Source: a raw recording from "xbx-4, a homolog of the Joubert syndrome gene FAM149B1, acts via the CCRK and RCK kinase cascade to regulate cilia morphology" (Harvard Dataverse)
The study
The authors study XBX-4, the worm homolog of the Joubert syndrome protein FAM149B1, in sensory cilia. The deposit holds GFP time-lapses of AWA, amphid and phasmid cilia in wild type and in mutants of dyf-18 (which encodes the CCRK kinase), with kymographs and particle velocity measurements.

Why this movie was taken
It is one of the wild-type AWA recordings, made to assess XBX-4 behaviour in cilia and compare it with dyf-18 mutants. All recordings were deposited, including ones filed as not moving or discarded, so movement should not be assumed. It shows a live worm's head at the cilia of the AWA olfactory neuron. Grey is XBX-4::GFP, apparently from a gpa-4-derived AWA promoter (inferred from the file name); dendrites and autofluorescence may also appear. One channel, single plane, so out-of-plane parts are missed. 265 frames, 0.301 s apart, 0 to 79.4 s; 512 x 512 px, 0.133 µm per pixel. No stimulus is recorded; age, immobilisation and orientation are unknown. Lightly smoothed, fixed contrast, gamma 0.6, no bleach correction; bright spots may clip. Probably motion-aligned: shifting black edges and whole-image jumps or rotations can be artefacts.

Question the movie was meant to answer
Where is XBX-4::GFP in wild-type AWA cilia, and does any of the signal move along them or not?

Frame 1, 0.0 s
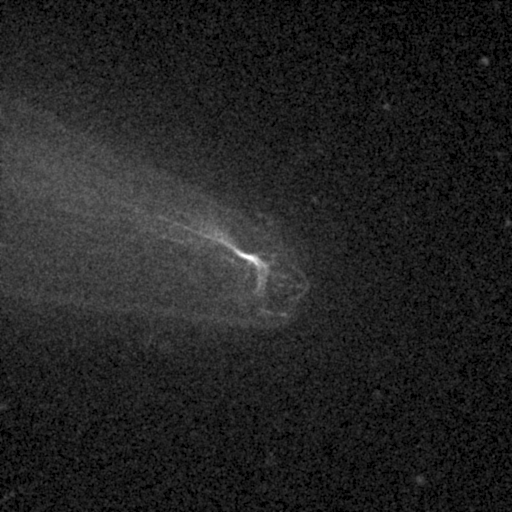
The system is a paired olfactory neuron, AWA, which detects odours such as diacetyl through receptors held in its cilia. Each AWA dendrite runs forward to the nose and ends in a single cilium, with one transition zone and a short stalk that then divides into as many as 80 thin branches spreading into the neighbouring lips [PMC3965213]. In worm cilia generally, kinesin-2 motors carry intraflagellar transport (IFT) trains outward and dynein-2 returns them; in AWA, the IFT protein OSM-6 is seen moving in the stalk and only very rarely in the thin branches [PMC11593760]. DYF-18/CCRK helps control cilium structure. The experiment asks whether XBX-4 travels like IFT cargo or stays put. Typical IFT speeds of roughly 0.5 to 1.3 µm/s would advance a particle about 0.15–0.4 µm between frames, so a bright one should be trackable.

At the start, XBX-4::GFP is unevenly distributed. It is strongest in a segment about 3 µm long just behind the nose tip, probably near the forward end of the stalk. A dimmer arm bends sharply from it across the head, plausibly ciliary branches. A faint thin process meets the segment from behind with a blurred haze beside it, so either could be the dendrite and the thin process could instead be a backward-running branch. Strong signal could reflect retention, a queue awaiting entry, or simply thicker cytoplasm. The fine outlines at the lips may be cuticle autofluorescence or faint branches. One frame cannot reveal movement.

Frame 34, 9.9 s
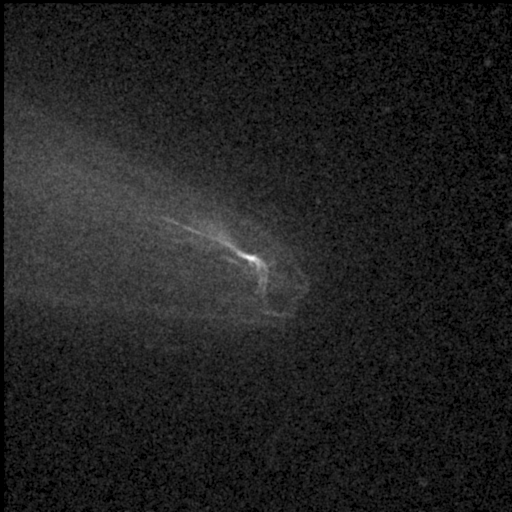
XBX-4::GFP keeps the same overall distribution for these ten seconds. The intense segment and the bent arm beyond it hold their place relative to the nose, dimming only slightly. A steady outline does not show that the molecules are retained, because a balanced flow along the cilium would keep the same shape.

Behind the segment, the main thin process looks more continuous, but its visibility rises and falls between moments. A slight change in focus or head tilt explains this better than protein arriving. A second, fainter process runs beside it, intermittently visible from the start, and a short strand lies close to the bright segment. These several thin strands could be backward-running ciliary branches or processes of the partner neuron, with the dendrite itself blurred in the haze alongside.

No spot can be followed along the thin process, the segment or the arm from frame to frame. A train about 30% brighter than its surroundings should have stood out, so bright, sparse cargo is unlikely here, but weaker trains could be hidden in the noise.

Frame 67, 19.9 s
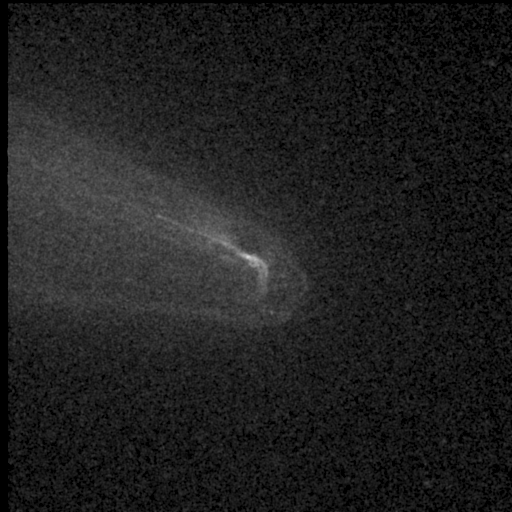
XBX-4::GFP still sits in the same compartments of AWA, the intense segment and the bent arm beyond it, although the segment has lost about a third of its brightness by 19.9 s. Its bend separates into finer strands, so some of its earlier brightness probably came from overlapping branches. Tissue autofluorescence falls far less and the lip outlines soften, so a focus change, with a little bleaching, explains the dimming better than protein leaving.

Behind the segment, the main process breaks up around 15 s and later looks continuous again, while its rear end stays nearly fixed. A short patch on the fainter parallel process also remains in place from about 15 to 18 s, then vanishes. IFT cargo would have moved roughly 1.5–4 µm in that time, so this patch is not being steadily transported; it is probably a stretch of process crossing the focal plane.

No bright particle runs along the segment, arm or thin process. Transport by fainter or closely spaced trains would leave the same steady outline, so the persistence of the pattern does not by itself show a long-lived pool.

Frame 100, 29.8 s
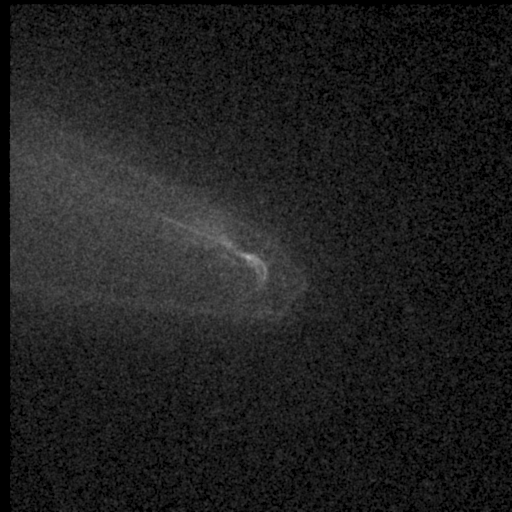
XBX-4::GFP remains in the same AWA segment and bent arm at thirty seconds, but the segment has now dimmed to about half its starting brightness. Tissue autofluorescence has fallen by only about 15%, so bleaching explains part and defocus probably most. The arm changes from a sharp bend with separable strands to a smoother, slightly shorter-looking crescent and the main process blurs; a small head roll or focus shift, with the arm's tip leaving the plane, is more likely than ciliary remodelling or protein withdrawal.

The fainter parallel process returns, and from about 23 to 28 s a short stretch of it stays at nearly the same distance behind the segment before fading by 29.8 s. This resembles the earlier stationary patch, strengthening the view that it is a fixed structure drifting through focus rather than passing cargo.

No XBX-4 spot makes a sustained advance or return along the segment, arm or thin process. That argues against bright, well-separated trains, but not against a dense stream of weak ones, which would look just as smooth and would be harder still to see as the cilium leaves focus.

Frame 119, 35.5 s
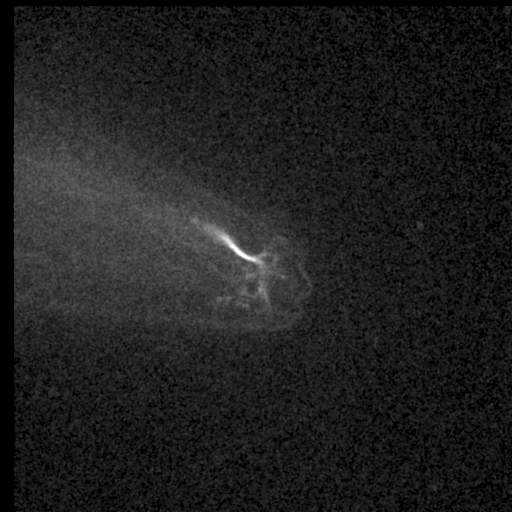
AWA's stalk and branched ciliary ending tilt into focus, with XBX-4::GFP along an intense shaft and, more dimly, in fine arms. The forward end of the shaft regains nearly its starting brightness between 32.2 and 33.4 s; the thicker part behind it brightens next, and a small spot at the shaft's rear end becomes clear by 35.5 s. Brightening therefore runs from front to rear, opposite to filling by IFT from the base, while strands several micrometres apart sharpen on both sides within about two seconds. That fits a head roll or focus shift; ciliary growth is far slower.

The rapid recovery shows that the earlier dimming was mainly focal. The "bent arm" now looks like part of a larger arbor rather than one branch. The sharp shaft also lies beside the earlier thin process and diverges from it toward the rear, where there had only been haze, so that thin process was probably a backward-running ciliary branch, or another process, and not this dendrite.

The bright shaft is nearly 6 µm long, whereas the AWA stalk measured elsewhere is about 2.5 µm [PMC11593760], so it probably combines the dendritic ending, periciliary base and stalk. Its brightness could reflect XBX-4 enrichment or simply greater thickness. No patch among the outer strands shows clear travel.

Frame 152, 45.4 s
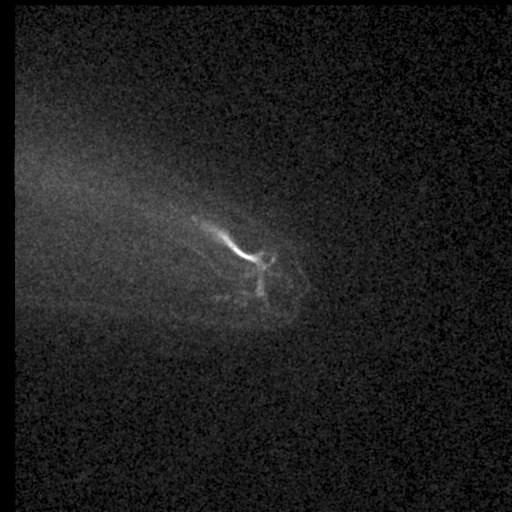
AWA now holds XBX-4::GFP in a nearly steady pattern: the intense shaft, the short fork at its forward end and the arm crossing the head stay in register for ten seconds. With the head steadier this is a better test of transport. A particle at typical IFT speed could cross the roughly 6 µm arm within this interval, yet none makes a clear, sustained advance or return from frame to frame, and neither shaft nor arbor visibly fills or empties. The stalk is where IFT is normally seen in AWA, but the shaft is near the top of the display range, so modest trains inside it would be hard to see. Bright, well-separated trains are unlikely in the arm; a weak or crowded flow is not excluded.

The finer pattern shifts modestly. By 45.4 s the fork and crossing arm stand out more, several outer strands weaken, and the thin curved strand behind the arbor remains. The rear half of the shaft dims by about a tenth while its forward bend does not. These mixed changes probably reflect a slight tilt through thin, overlapping branches; local redistribution of XBX-4 is possible, but nothing shows protein passing between branches.

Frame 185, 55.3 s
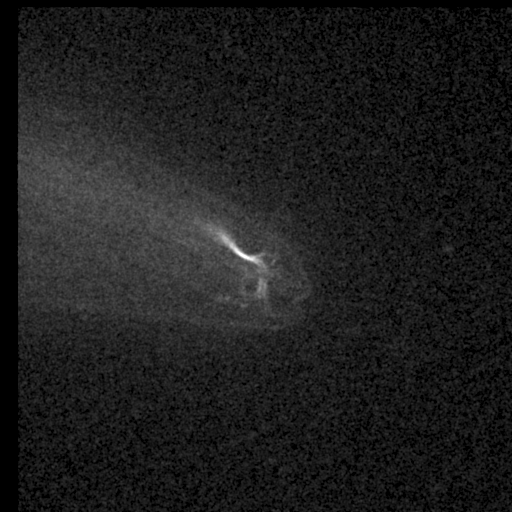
AWA keeps its XBX-4::GFP in the same shaft, fork and crossing arm through 55.3 s, but the brightest part of the shaft slowly shifts forward. The rear of the shaft dims by about a sixth and its small rear spot fades gradually without moving, while the forward bend becomes slightly brighter. A slow tilt that lowers the rear out of focus fits best; the boundary creeps at only about 0.1 µm/s, well below IFT speed, though a slow redistribution of protein cannot be excluded from this alone. The spot, being stationary, is probably dendrite or ciliary base. The small loop beside the arm keeps its former place as it comes and goes, as expected of a thin fixed branch near the edge of focus.

No single patch makes an unambiguous advance or return. Along the crossing arm, however, weak brightness fluctuations tend to recur farther from the stalk a second or so later, as if drifting outward at about 0.5–0.7 µm/s. This is in the IFT range and might be dim, crowded cargo, but it is close to the noise and flicker from tilting, overlapping branches could imitate it. A mostly retained pool is therefore not established.

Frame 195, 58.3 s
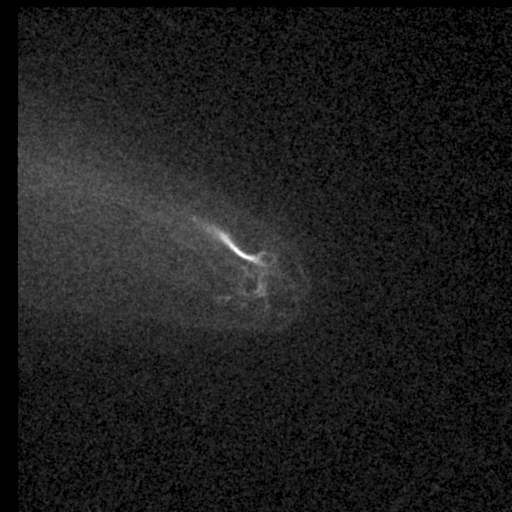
AWA's ciliary arbor appears to be rocking through the focal plane rather than remodelling, while XBX-4::GFP stays in the same compartments. The fork at the shaft's forward end looks like a nearly closed ring about 2 µm across at 56.2 s, is more open around 57.4 s, and closes again by 58.3 s. Ciliary branches would not be expected to fuse and separate that quickly, so the ring is probably two curved branches overlapping in projection as the head tilts slightly.

By 58.3 s the crossing arm has thinned and its neighbouring loop is crisper, while the rear half of the shaft brightens and its small rear spot sharpens again. That return, after the earlier fading, supports a fixed piece of dendrite or ciliary base coming back into focus and argues against the earlier forward shift of brightness having been protein moving along the shaft.

No bright particle makes a sustained advance or return in these three seconds. With the focus changing this much, weak or crowded trains would be lost, so the interval says little about whether XBX-4 is retained or flowing.

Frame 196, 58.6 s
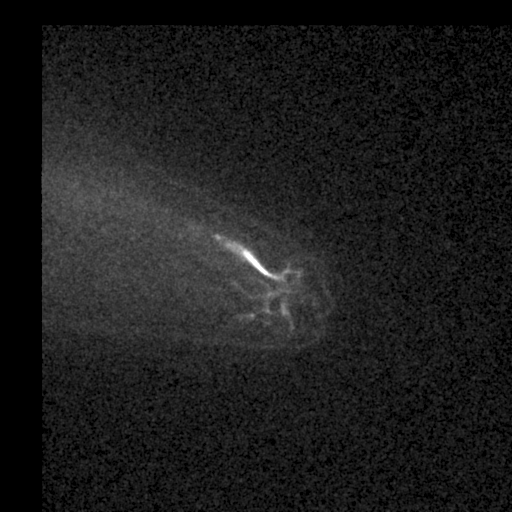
AWA's ciliary arbor probably tilts abruptly into a different plane here, and XBX-4::GFP now outlines several fine branches at once. In a single 0.3 s step, the ring at the shaft's forward end opens into short prongs, the loop beside the crossing arm breaks up, and separate strands sharpen on the arm's forward and rearward sides. IFT would carry protein only about 0.15–0.4 µm in that time, so it cannot fill branches spread over several micrometres. The ring's opening supports overlapping branches rather than a closed structure. The whole-image jump is mostly realignment, since the head shifts almost exactly with the frame edge.

The spot at the shaft's rear end is sharper and the stretch joining it to the core is brighter, but its distance from the forward bend hardly changes. That again fits fixed dendrite or ciliary base coming into focus. The small patch behind the arbor also stays put. Neither shows transport, though one short interval cannot exclude it.

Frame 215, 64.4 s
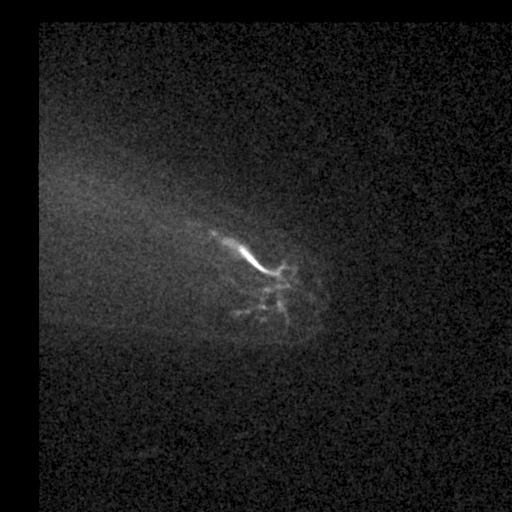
AWA's arbor settles into its new tilt, and XBX-4::GFP stays in the same set of branches for nearly six seconds. The spot at the shaft's rear end keeps its distance from the forward bend from 58.6 to 64.4 s; IFT cargo would have covered about 3–7.5 µm in that time, so this spot is not a steadily moving train and remains best explained as fixed dendrite or ciliary base. The long foremost branch also stays put, but as a piece of anatomy it does not test transport inside it.

The curved strand behind the arbor is at its clearest just after the tilt and has lost about half its contrast by 64.4 s, while a junction deeper in the arbor looks brighter. No patch is seen crossing between them, so slight tilting through focus is more likely than XBX-4 moving between branches. No streak of moving signal stands out along the shaft's forward end or the crossing arm. The rear of the shaft is bright enough to hide modest trains, and the rest is thin and dim, so faint or crowded traffic is not excluded and retention is not shown.

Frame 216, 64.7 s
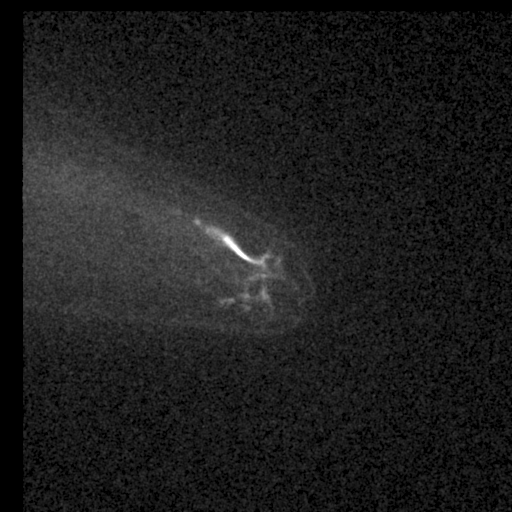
AWA's ciliary arbor does not visibly reorganise in this single 0.3 s step, and XBX-4::GFP stays in the same shaft, prongs and branches. The apparent jump of the head is realignment: the spot at the shaft's rear end, the shaft core and the forward bend all shift together with the frame edge.

Once that shift is removed, the rear spot keeps its distance from the core to within about 0.1 µm, whereas IFT cargo would typically advance 0.15–0.4 µm. This adds modest support for fixed dendrite or ciliary base, though one step cannot rule out a paused particle.

The small differences in the deeper arbor, including a softer junction, are barely larger than the noise between any two frames, and no patch is seen leaving. They do not show XBX-4 accumulating there or departing, and one step cannot distinguish a retained pool from a steady flow.

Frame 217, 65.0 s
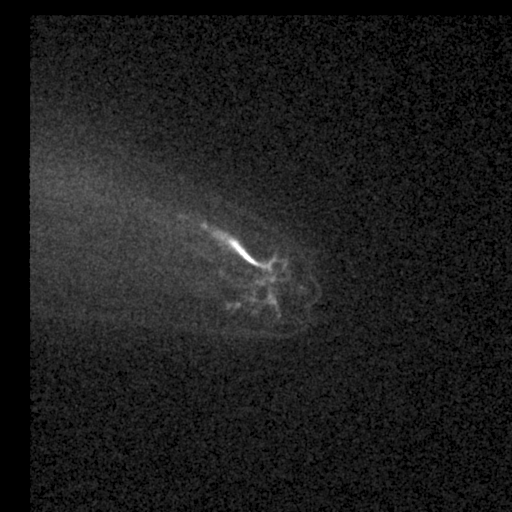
AWA's arbor shows no resolved change in this 0.3 s step, and XBX-4::GFP stays in the same compartments. The prongs ahead of the shaft look a little more like a closed ring and the crossing arm more broken, but these differences are about the size expected from noise between neighbouring frames, so neither branch movement nor a tilt can be claimed. IFT would carry protein only about 0.15–0.4 µm in this time and could not redraw loops spread over several micrometres in any case.

The rear spot, shaft core and patch behind the arbor keep nearly the same spacing after realignment, which suggests fixed structures. A faint spot just behind the nose outline may be a branch seen end-on or cuticle signal; one interval cannot show whether it moves. The step neither supports nor excludes transport.

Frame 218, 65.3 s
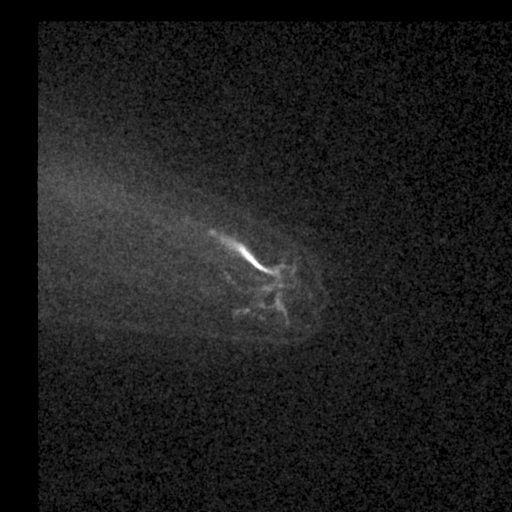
AWA's arbor again shows no resolved change, and XBX-4::GFP stays in the same shaft and branches. The ring ahead of the shaft looks more open and a second small loop less distinct, but the step is no larger than the usual noise between frames, so it need not mean that the head has rocked.

Behind the shaft's rear spot, a faint stretch about 3 µm farther back, probably dendrite, is hardly visible in this frame; its dimming is within noise, so nothing suggests that protein left it for the base. After realignment, the rear spot, shaft bend, patch and foremost long branch keep their spacing to within roughly 0.2 µm. These are fixed landmarks, and their stability does not tell whether XBX-4 inside the cilium is moving.

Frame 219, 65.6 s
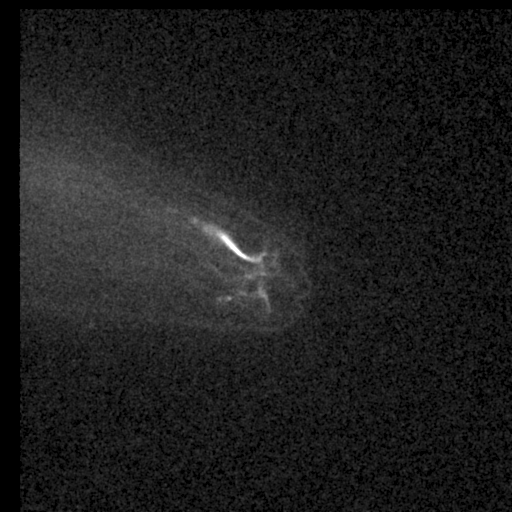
AWA's ciliary arbor keeps its form, and XBX-4::GFP stays in the same compartments through this 0.3 s step. The nearest prong looks more like a smooth hook and the gap among the deeper branches is softer, but such differences are at the level of frame-to-frame noise; branch remodelling would be far slower, and a tilt is possible but not shown.

The faint dendrite-like stretch is again visible about 3 µm behind the rear spot, in the place where it was before, so it is most simply a constant dim process close to the detection limit rather than protein arriving or leaving. The curved strand and the neighbouring patch vary in beading, but neither shows a spot setting off along a branch.

After realignment, the rear spot, shaft bend, patch and foremost branch keep their spacing to roughly 0.2 µm, as fixed anatomy should. Faint or slow transport stays unresolved.

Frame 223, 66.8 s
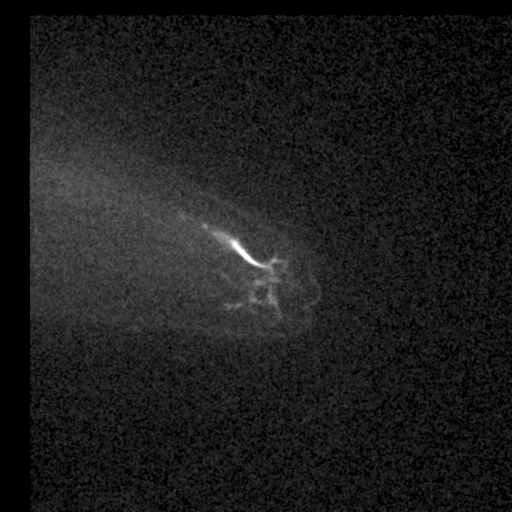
AWA's ciliary arbor stays essentially in the same view over these 1.2 s, with XBX-4::GFP in the same compartments. The prongs ahead of the shaft and the roughly square gap among the deeper branches look sharper in some frames than others, but the fluctuations are no greater than in steady stretches of the recording, so they are not good evidence of repeated rocking. The gap, the prongs and the crossing branches keep their positions, and nothing fills outward from the base.

Behind the shaft, the faint dendrite-like stretch is near the limit of visibility throughout but always about 3 µm from the rear spot. IFT cargo would have travelled roughly 0.6–1.6 µm, so the stretch probably marks a fixed part of the process rather than steadily moving cargo. The rear spot also keeps its place while slowly losing contrast, in line with a gradual focus drift. No XBX-4 particle is seen moving; faint or crowded trains remain possible.

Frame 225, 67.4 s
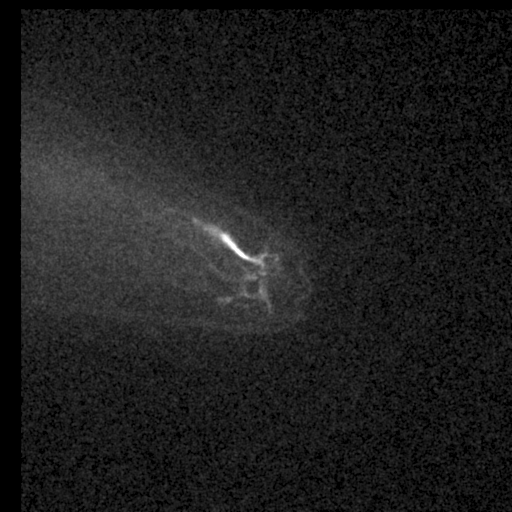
AWA's arbor shows no abrupt change here, and XBX-4::GFP stays in the same compartments. A thin curved strand runs rearward from the arbor beside the shaft; it can be traced for 5–7 µm at 67.4 s. Its contrast is about the same at 66.8, 67.1 and 67.4 s, so it has not just been filled or newly revealed; it is a faint standing process that is easier to see in some frames. Its front end seems to meet the arbor, which makes a backward-running ciliary branch plausible, although an overlapping process from the partner neuron remains possible.

The shaft's rear spot continues to soften gradually into a smoother taper, and the faint stretch about 3 µm behind it does not move closer. This fits one continuous dendrite partly in focus, with the "spot" perhaps just its sharpest part. The square gap among the deeper branches persists. No XBX-4 particle visibly advances or returns, but faint or crowded trains remain unresolved.

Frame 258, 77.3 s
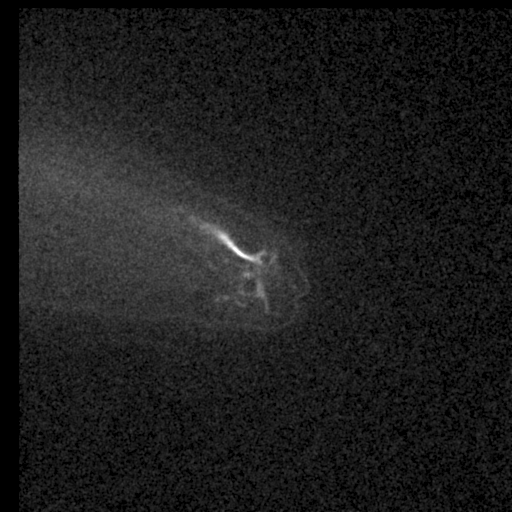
AWA's XBX-4::GFP stays in the same shaft and arbor for ten more seconds, while the head probably tilts slowly through focus. The rear of the shaft dims by about 15% and its rear spot fades into the taper, whereas the forward bend becomes brighter; tissue autofluorescence falls by only about half as much as the shaft, so bleaching explains part of the dimming and a change of plane most of this mixture. The backward-running strand is slightly weaker and the patch behind the arbor fainter, while a small bright loop near the arm is distinct by 75.8 s and persists at 77.3 s. It could be another fine branch tilting into view, since no XBX-4 is seen travelling into it and new ciliary growth would probably be slower.

The shaft's rear taper and the tip of the foremost long branch hold their places, which shows that the cilium is not remodelling but does not test movement inside it. Followed frame by frame, neither the shaft's forward end nor the crossing arm shows a moving streak in this stretch. Bright trains are therefore unlikely, but weak or crowded ones could be hidden, especially in the brightest part of the shaft.

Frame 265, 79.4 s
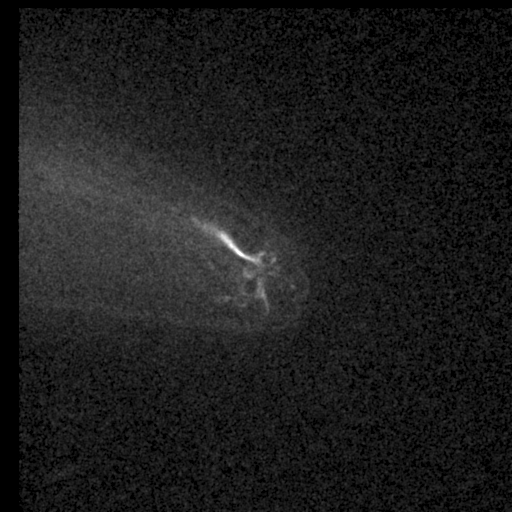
AWA ends the recording with XBX-4::GFP still strongest in the shaft and weaker in the same branches, while its arbor probably tilts slightly once more. Over these 2.1 s the shaft's rear taper, its forward bend and the tip of the foremost long branch keep their places, and no bright patch makes a sustained advance or return. The spot just behind the nose edge brightens and fades but stays put, so it is probably a fixed branch end or cuticle signal rather than a moving particle. A small loop beneath the shaft's forward end is clearer by 79.4 s and the prongs look like a near-closed ring, which fits overlapping branches seen in a slightly different plane.

Across the movie, XBX-4 occupies a persistent pattern, enriched in the shaft or simply brighter where the process is thicker. Bright, well-separated trains did not appear. A weak outward drift along the crossing arm, mainly between about 42 and 56 s, was the only hint of transport, and it is not secure. A retained pool and a steady, weak flow through the stalk would both look like this.

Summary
AWA detects odours through receptors held in its cilium at the nose: a single short stalk that splits into as many as 80 branches [PMC3965213]. The cilium is built by IFT, in which kinesin-2 carries cargo outward and dynein-2 returns it; in AWA the IFT protein OSM-6 is seen moving in the stalk and very rarely in the branches [PMC11593760]. XBX-4::GFP was strongest in a segment behind the nose tip and weaker beyond it. During the first 30 s this segment dimmed to about half, mostly because the cilium left focus. From about 32 to 35.5 s, an intense shaft and a fan of fine branches came into view from front to rear, the wrong direction and too fast for growth or filling by IFT. The shaft probably combines distal dendrite, periciliary base and stalk, though no marker confirms this. A thin process that had seemed to be the dendrite then proved to lie beside the shaft and is more likely a backward-running branch. From 35.5 to about 57 s the rear of the shaft slowly lost focus; the head tilted again at about 58.3–58.6 s, sharpening the rear end and several branches at once, and the view then drifted slowly back until 79.4 s. XBX-4 stayed in the same shaft and branches throughout. Small frame-to-frame changes at 64–67 s were at noise level.

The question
The movie answers this partly. XBX-4::GFP is brightest in the shaft around the presumed ciliary base and stalk and extends weakly into AWA's ciliary branches, as seen at 35.5, 64.4, 65.6 and 79.4 s. Whether the shaft is truly enriched or just thicker is unresolved. Followed frame by frame, no bright particle moved along the shaft, arm or thin processes; trains about 30% brighter than their surroundings should have been visible in the arm and thin processes, but the brightest part of the shaft is clipped and tests little. The one hint of transport is a weak outward drift along the crossing arm at about 0.5–0.7 µm/s, mainly from 42 to 56 s. It is stronger than in comparable background tissue but absent in the rest of the movie, so it may be tilting branches. In another wild-type AWA recording of the same set (AWA-wt_049), with the stalk in steady focus, XBX-4 signal streams outward along the stalk at roughly 0.6–1 µm/s. The failure to see clear movement here is therefore not good evidence that XBX-4 is stationary; fixed landmarks and a steady outline are equally expected if it flows through.

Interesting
First, XBX-4 signal drops to about half within 1 µm where the shaft meets the branches (35.5, 64.4 and 79.4 s). Division of one stalk into many thin branches could produce this by itself; a gate or binding zone limiting entry is a further possibility. Confidence in the drop is high, but in a gate low. A transition-zone marker and a volume-filling fluorophore would distinguish these.

Second, the bright shaft core has a fairly abrupt rear edge against a dimmer taper (64.4–65.6 and 79.4 s). The shaft measures about 4.5–5.7 µm, longer than the roughly 2.5 µm stalk reported for AWA [PMC11593760], and other wild-type recordings here show a bright swelling behind a narrower neck, so the core may be the periciliary compartment. Part of the edge is focus, since it sharpened and softened as the head tilted. Confidence is moderate in the step and low to moderate in its meaning. Z-stacks with a basal-region marker would test it; bleaching only the core would show whether XBX-4 exchanges across the edge.

Third, thin strands run backward beside the shaft: a straight one about 12 µm long in the first 30 s and a curved one roughly 10 µm long from 35.5 s onward, clearest just after 58.6 s. Another wild-type recording (AWA-wt_054) shows similar thin strands running backward beside a brightly filled dendrite, which favours recurrent AWA branches over the partner neuron's process. Confidence is moderate; labelling one AWA and imaging in three dimensions would settle it.

